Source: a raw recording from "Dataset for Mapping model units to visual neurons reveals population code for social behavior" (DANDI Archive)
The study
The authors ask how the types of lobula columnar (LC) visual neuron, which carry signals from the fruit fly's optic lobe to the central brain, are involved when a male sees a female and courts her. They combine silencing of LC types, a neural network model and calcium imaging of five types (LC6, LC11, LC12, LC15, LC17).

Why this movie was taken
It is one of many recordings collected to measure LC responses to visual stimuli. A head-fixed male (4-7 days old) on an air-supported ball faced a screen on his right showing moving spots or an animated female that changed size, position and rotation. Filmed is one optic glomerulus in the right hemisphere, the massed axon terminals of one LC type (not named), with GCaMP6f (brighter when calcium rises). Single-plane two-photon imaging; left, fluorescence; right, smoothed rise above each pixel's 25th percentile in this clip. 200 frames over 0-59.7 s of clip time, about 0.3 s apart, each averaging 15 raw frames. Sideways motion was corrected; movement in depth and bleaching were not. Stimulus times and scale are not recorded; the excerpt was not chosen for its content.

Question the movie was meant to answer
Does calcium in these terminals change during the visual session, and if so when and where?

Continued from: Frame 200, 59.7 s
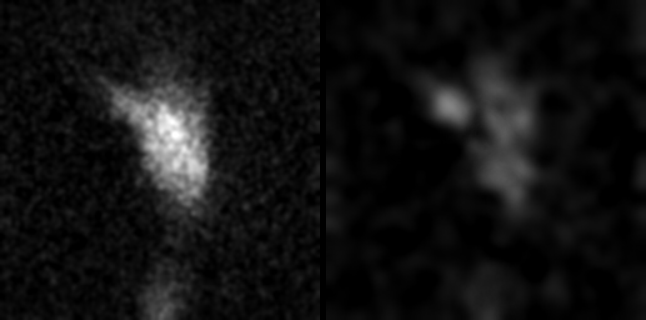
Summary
Lobula columnar axons of one type converge in an optic glomerulus. There, spikes open calcium channels in their terminals and drive transmitter release onto central-brain neurons. GCaMP6f reports that calcium.

From 0 to about 58.2 s, the terminals show no convincing rise shared across the population. Instead, the tip, margins and lower end trade signal with a separate neurite patch while the arbor's outline changes. The patch leads at 22.8, 41.4 and 50.7 s; the edges lead at 24.0, 44.1 s and, with brief lapses, through 34.2-39.3 s. The brain's sideways displacement tracks these swings almost perfectly (correlation 0.96 with the tip, -0.98 with the patch), so they are very probably brain movement, with a depth component that reshapes the arbor. After 48.0 s the swings are quicker and reach further toward the edge-dominant side, and at 51.3 and 57.3 s the edges rise abruptly around a core that falls below baseline. Background drops at 7.2-9.0 and 13.2-15.0 s are probably not calcium.

At 58.5-58.8 s, core and edges brighten together, probably through synchronous firing of many axons. The glomerulus reaches nearly 40% above its level at matched displacements, and most of this clears by 59.4-59.7 s, at a speed GCaMP6f can follow.

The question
The movie answers the question partly. Calcium probably rises once across much of the terminal population, at 58.5-58.8 s, throughout the core, upper margin, tip and lower end, strongest along the core side opposite the tip and at the lower end. The neurite patch looks near baseline, but is modestly brighter than when the brain was similarly displaced before. A weak rise remains in the core and at the tip's base at 59.7 s.

Earlier changes, such as those at 22.8, 41.4 and 51.3 s, cannot be read as calcium, because they follow the brain's displacement, the arbor changes shape and its regions change in opposite directions. The patch is also cut by the frame edge and partly filled by mirroring when it looks brightest. Smaller local responses could be hidden among these changes or during the two background drops. Without stimulus times, the movie cannot show that a visual stimulus caused any change.

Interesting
1. The neurite patch seems to share in the transient, by roughly 20-30% over matched displacements. If it is the axon bundle, calcium entry may not be confined to the terminals in the glomerulus. Confidence is low, since the patch is dim, at the frame edge and may be changing depth. Volumetric imaging with a calcium-insensitive red marker, plus mapping of tagged presynaptic calcium channels, would test this.

2. The transient is uneven across the glomerulus. A subset of axons may have fired more strongly, or some spatial order may survive among the terminals, although sparse labelling found no clear retinotopy in most LC glomeruli (PMC5293491). Confidence is low, because movement and uneven labelling could do the same. Sparse labelling, with spots at different visual positions, would separate these.

3. The transient follows about ten seconds of quicker, sometimes abrupt, tissue shifts. The fly may have been more active, and its behavioural state may affect LC output, or a stimulus may have driven both. Confidence is low with one event. Ball tracking during motion-corrected imaging, with and without stimuli, would test it.

